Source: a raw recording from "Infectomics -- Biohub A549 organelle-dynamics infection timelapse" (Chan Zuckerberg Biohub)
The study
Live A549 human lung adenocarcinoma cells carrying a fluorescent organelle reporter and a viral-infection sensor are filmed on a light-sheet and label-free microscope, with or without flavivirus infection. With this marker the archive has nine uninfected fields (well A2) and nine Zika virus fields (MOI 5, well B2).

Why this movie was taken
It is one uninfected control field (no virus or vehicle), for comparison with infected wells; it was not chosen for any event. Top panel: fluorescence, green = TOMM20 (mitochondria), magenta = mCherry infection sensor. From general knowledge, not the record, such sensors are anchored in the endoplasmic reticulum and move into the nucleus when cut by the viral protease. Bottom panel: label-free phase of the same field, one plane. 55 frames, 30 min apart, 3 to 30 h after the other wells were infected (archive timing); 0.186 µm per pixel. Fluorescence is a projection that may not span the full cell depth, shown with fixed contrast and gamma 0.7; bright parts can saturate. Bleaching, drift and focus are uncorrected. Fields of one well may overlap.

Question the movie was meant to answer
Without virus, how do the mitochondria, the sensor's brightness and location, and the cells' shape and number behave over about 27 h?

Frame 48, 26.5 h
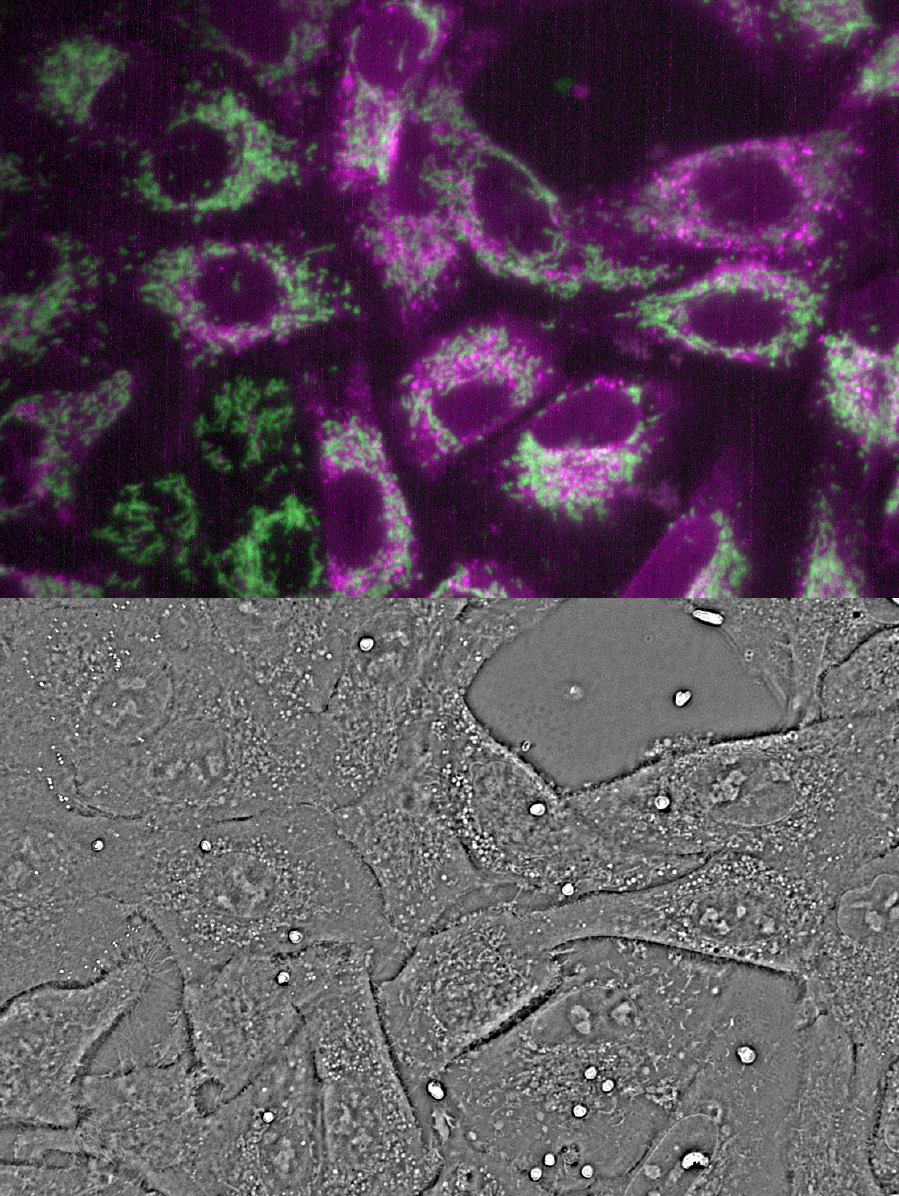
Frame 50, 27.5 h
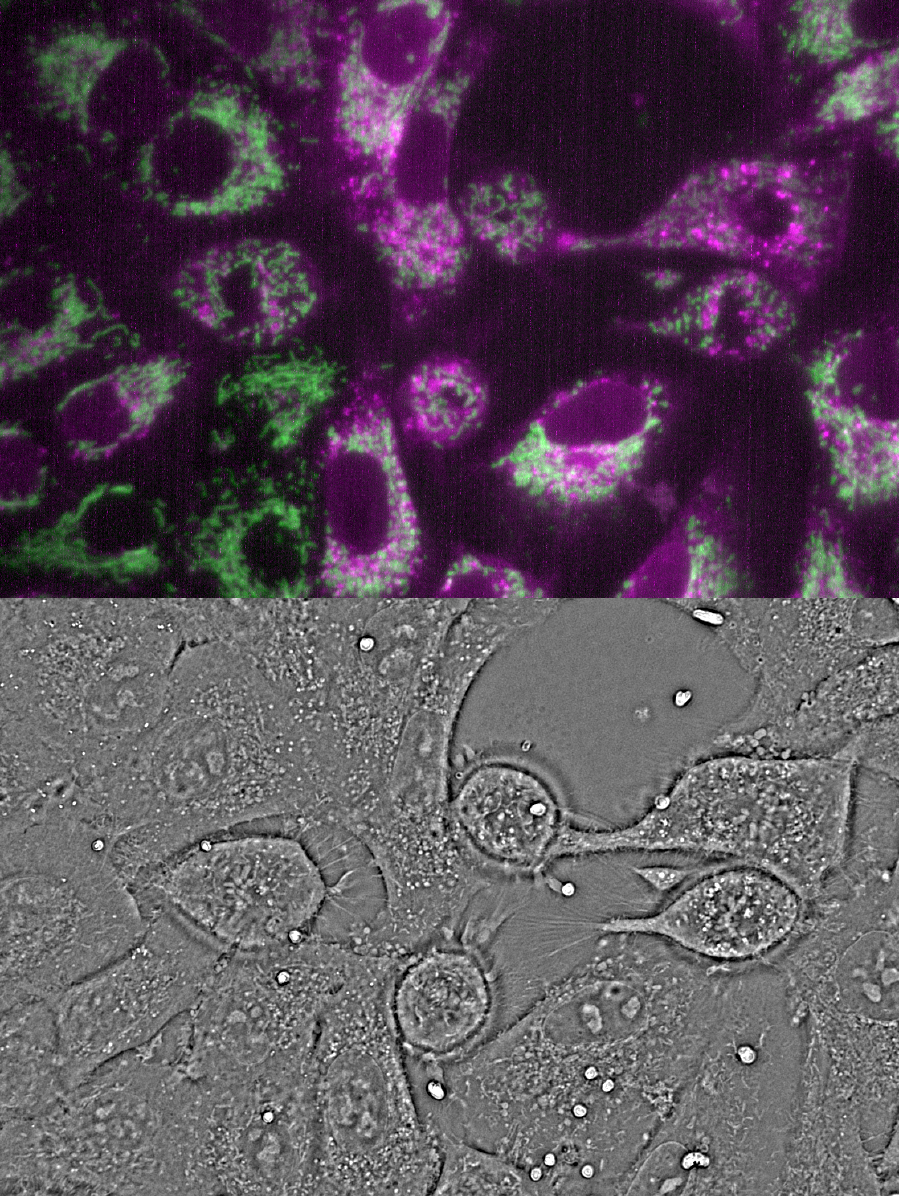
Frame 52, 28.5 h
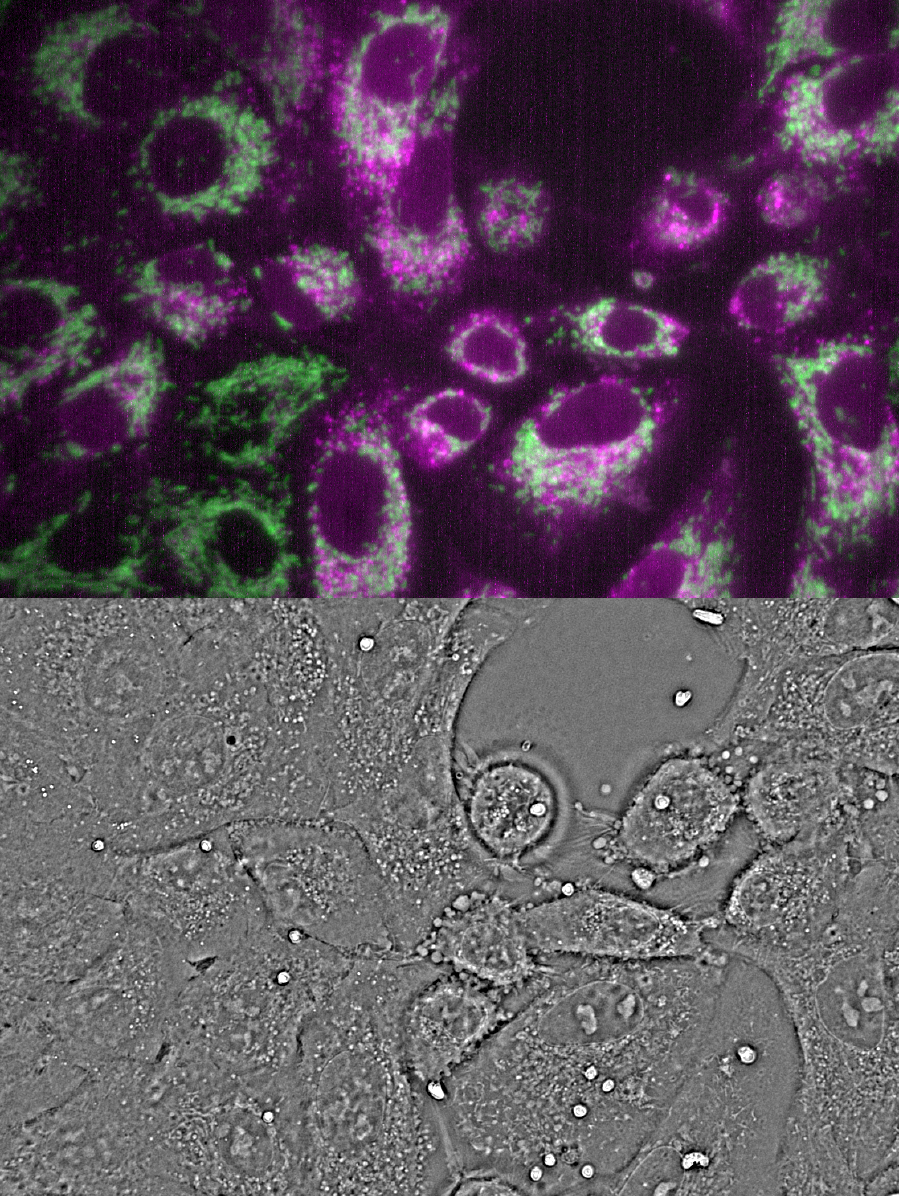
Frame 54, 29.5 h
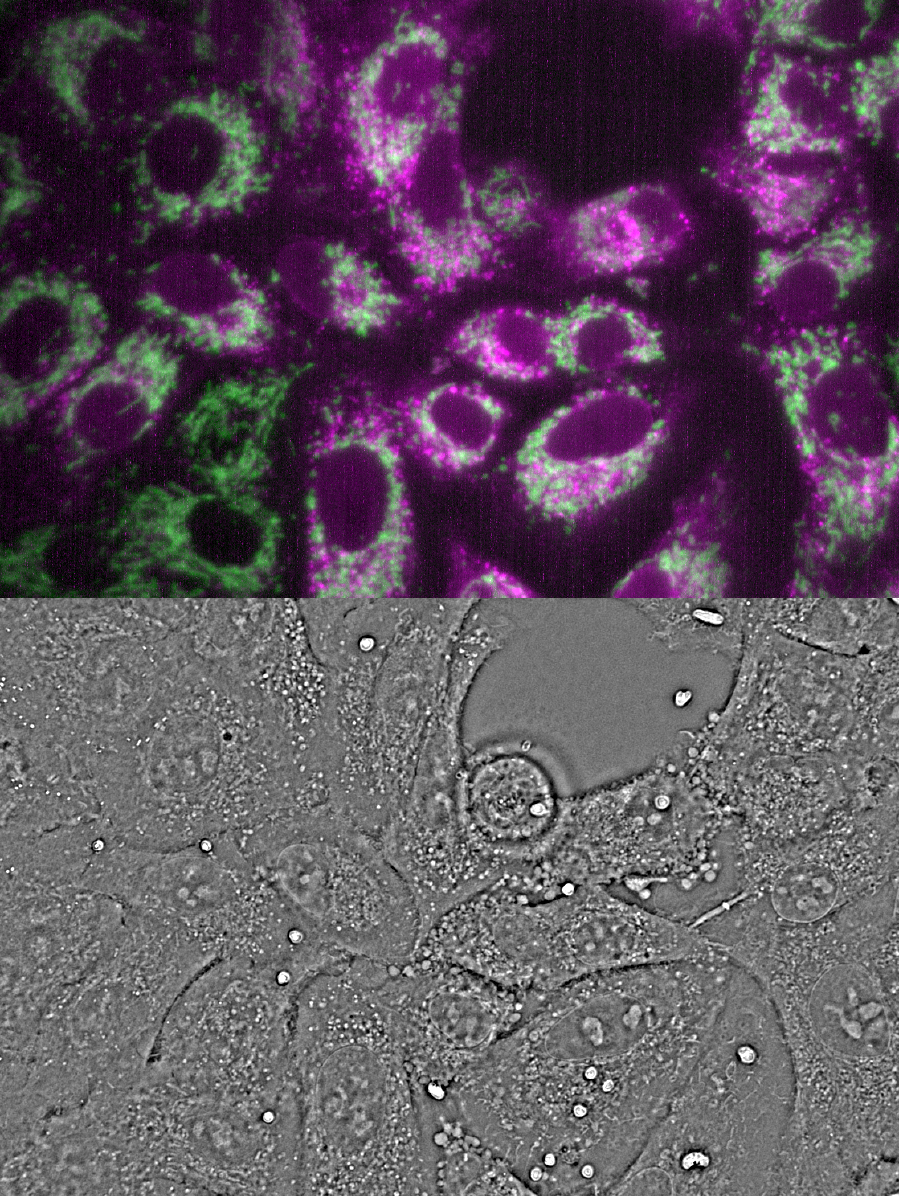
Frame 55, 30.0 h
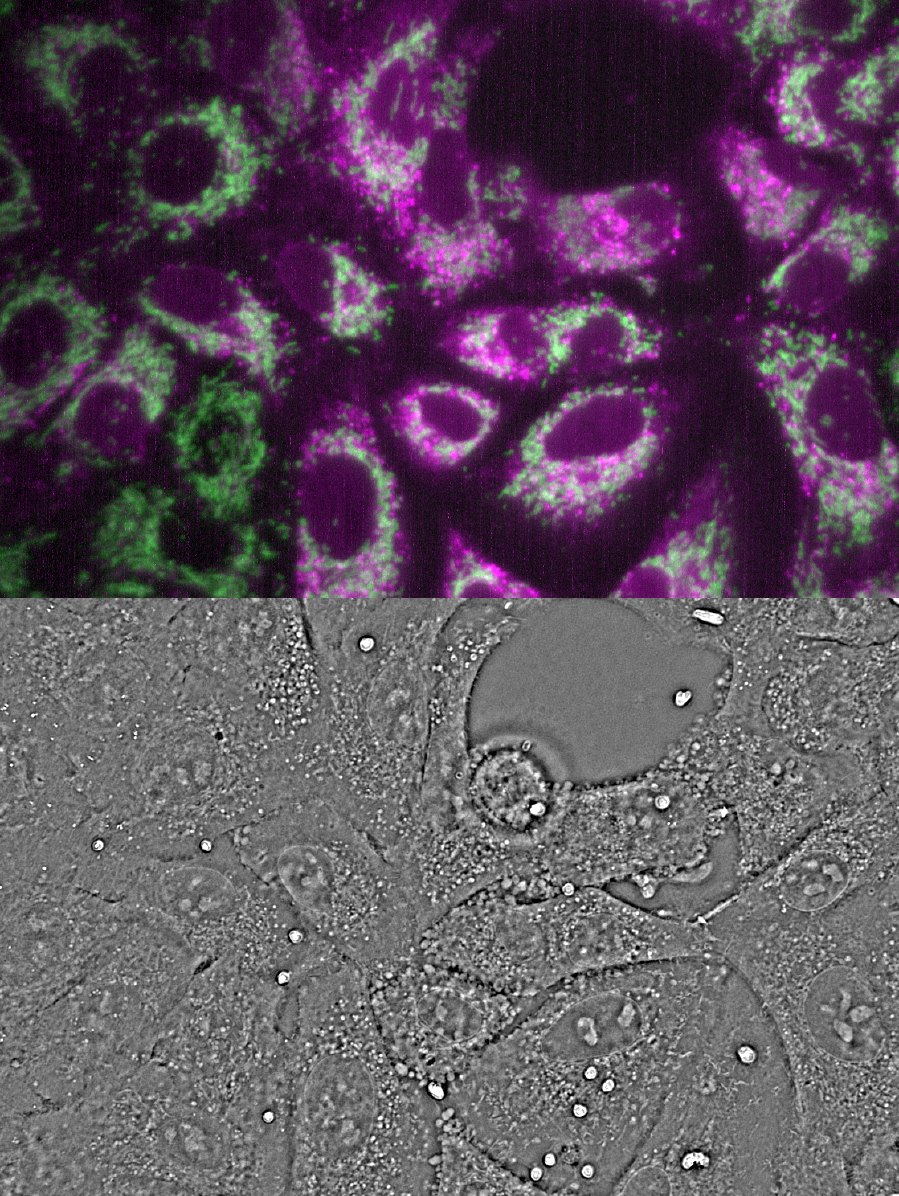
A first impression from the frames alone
One cell stays round for about 3 h with thread-like mitochondria while its neighbours divide. Seen: the cell is round from 27.0 to 30.0 h with no anaphase or re-formed nucleus, while four neighbours that rounded within the same hour divided by 28.5 h. Its TOMM20 stays as short curved threads around a dark centre rather than collapsing into dots, and the outline and the mitochondrial area in view shrink steadily. It carries few sensor puncta compared with the other rounded cells. Established: a delayed spindle checkpoint can prolong mitosis, and mitochondria normally fragment in mitosis. Inference: candidates are mitotic arrest with partial loss of mitotic fission, slippage, early death, or rounding that is not mitotic. A cell growing taller than the imaged depth could mimic the shrinkage.

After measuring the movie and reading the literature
One untreated cell stalls round for three hours
In an untreated culture, one lung cancer cell lost its visible nucleus and rounded up as if to divide, then stayed round for at least three hours until filming ended while its neighbours divided within about an hour; its thread-like mitochondria were nothing special, and the cause and outcome are unknown.

What cannot be tested comes first: there is no chromatin or spindle marker, no z-stack, and filming stops before the outcome. Mitotic arrest is therefore an inference about one cell in one well.

Seen: a cell beside the open gap has plain nucleoli and nuclear rim at 21.5-23.5 h; they fade over the next two hours and are gone at 26.5 h. Half an hour later it is a ball with retraction fibres and no nuclear outline. A neighbour goes through the same steps and divides. Four of four neighbours that rounded within the same hour were round for one or two frames and had split by 28.0-28.5 h. The target is round in all seven remaining frames, with no furrow and no new nucleus: at least 3.0 h.

Rarity: of 30 other mitotic roundings listed by eye in five control movies, none stayed round beyond two frames. A ring detector recovered only 16 of the 30, with a longest run of three frames including daughters, so it supports the eye count only in part. One rounding cut by the image border lasted about two to three frames. Fields may overlap.

Against the first reader: threads are also seen in at least four ordinary dividers; branch length overlaps (1.8-2.6 against 1.6-3.5 um) and sensor puncta are normal. Merged thread components were longer in the target (26-85 against 10-52 um), but projection merges touching threads. Lost fission is therefore unsupported, not excluded.

Against my reading: the mitochondria-free centre is weaker than in most mitoses and no longer distinct at 29.5-30 h. Scattered chromosomes could do this, but so could a non-mitotic rounded cell.

Shrinkage is real in view: outline 287 to 174 um2, TOMM20 area 140 to 56 um2 from 27.5 h, while the field brightens and stays sharp. A projection of limited depth could produce the TOMM20 loss, the filled centre and the apparent thread length; it could not produce three hours of roundness, which is read in the separate phase plane. The fall in phase outline could partly reflect the cell moving through that single plane.

The best explanation is a spontaneous mitotic delay or arrest (about 0.72). Cause is untested; light can prolong mitosis, though neighbours divided on time. The nearest opened paper, PMC9520339, already describes A549 cells held in mitosis for hours by drugs. What is left is one untreated, truncated example; no source paper exists. The archive's z-stack and predicted nucleus channel could settle it.

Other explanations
(1) Mitotic arrest from failed mitochondrial fission: about 0.03. For: threads persist; longer merged components. Against: ordinary dividers in the well have threads of the same branch length. (2) Non-mitotic rounding or detachment: about 0.15. For: a shrinking cell beside a gap, weak chromatin gap. Against: loss of nucleoli before rounding. (3) Death in mitosis by 30 h, as the outcome of an arrest: about 0.2. For: -39% outline and beaded margin at frame 55. Against: no fragmentation; threads to frame 54. (4) Slippage under way at 29.5-30 h, as outcome: about 0.1. For: a faint circular contour in phase at frame 54. Against: TOMM20 threads follow similar arcs, no sensor-filled nucleus, no flattening. (5) Light-induced prolongation, as cause: about 0.3. For: strong light is known to prolong mitosis. Against: 4 neighbours under the same light divided on time. (6) Artefact for the duration: under 0.02; cell texture changes in every frame and fixed beads do not move. For the thread shape, centre/rim ratio and shrinkage the projection is a real rival (see full report).

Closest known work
Nearest: PMC9520339 (passages opened): A549 filmed every 15 min for 48-72 h; drug-arrested A549 stay in mitosis for hours and mostly slip (80-90%); it counts division after arrest when mitosis exceeds 3 times the control mean. Same: cell line, long round phase. Differs: drug-induced; what is left as new is only one untreated, truncated case with TOMM20 in view. PMC10620154 (opened): light prolongs RPE1 mitosis from about 20 to 29 min on average; minutes, not hours. PMC7429963 (opened): Drp1 in drug-induced mitotic arrest, including A549; calls mitotic mitochondria highly fragmented. PMC13398926 RoundMi (opened): mitochondria shorter in mitosis, longer after DRP1 loss; maximum projection distorts shape in rounded cells. PMC8186483 (opened): HEK293T without Myo19 keep elongated, networked mitochondria in prometaphase. Abstracts only: PMC3542011, PMC7893169 and PMC7098889.

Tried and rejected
A fixed-circle edge fit failed at frame 49 (elongated cell), replaced by a dynamic-programming contour. The first round-cell detector gave no output and was rewritten. The rewritten detector finds only 16 of 30 listed mitoses, so the eye count carries the rarity claim. Skeleton component length was set aside because touching threads merge in projection. Long-round candidates viewed and rejected: other4 51-54, spread cell with nucleus; other3 46-55 right edge, cell with an interphase nucleus; other5 42-52, a division whose daughter re-spread with a nucleus by about frames 44-45; other5 left edge, round about 2-3 frames, cut by the border and not counted among the 30. Bleaching or global focus loss as the cause of shrinkage.

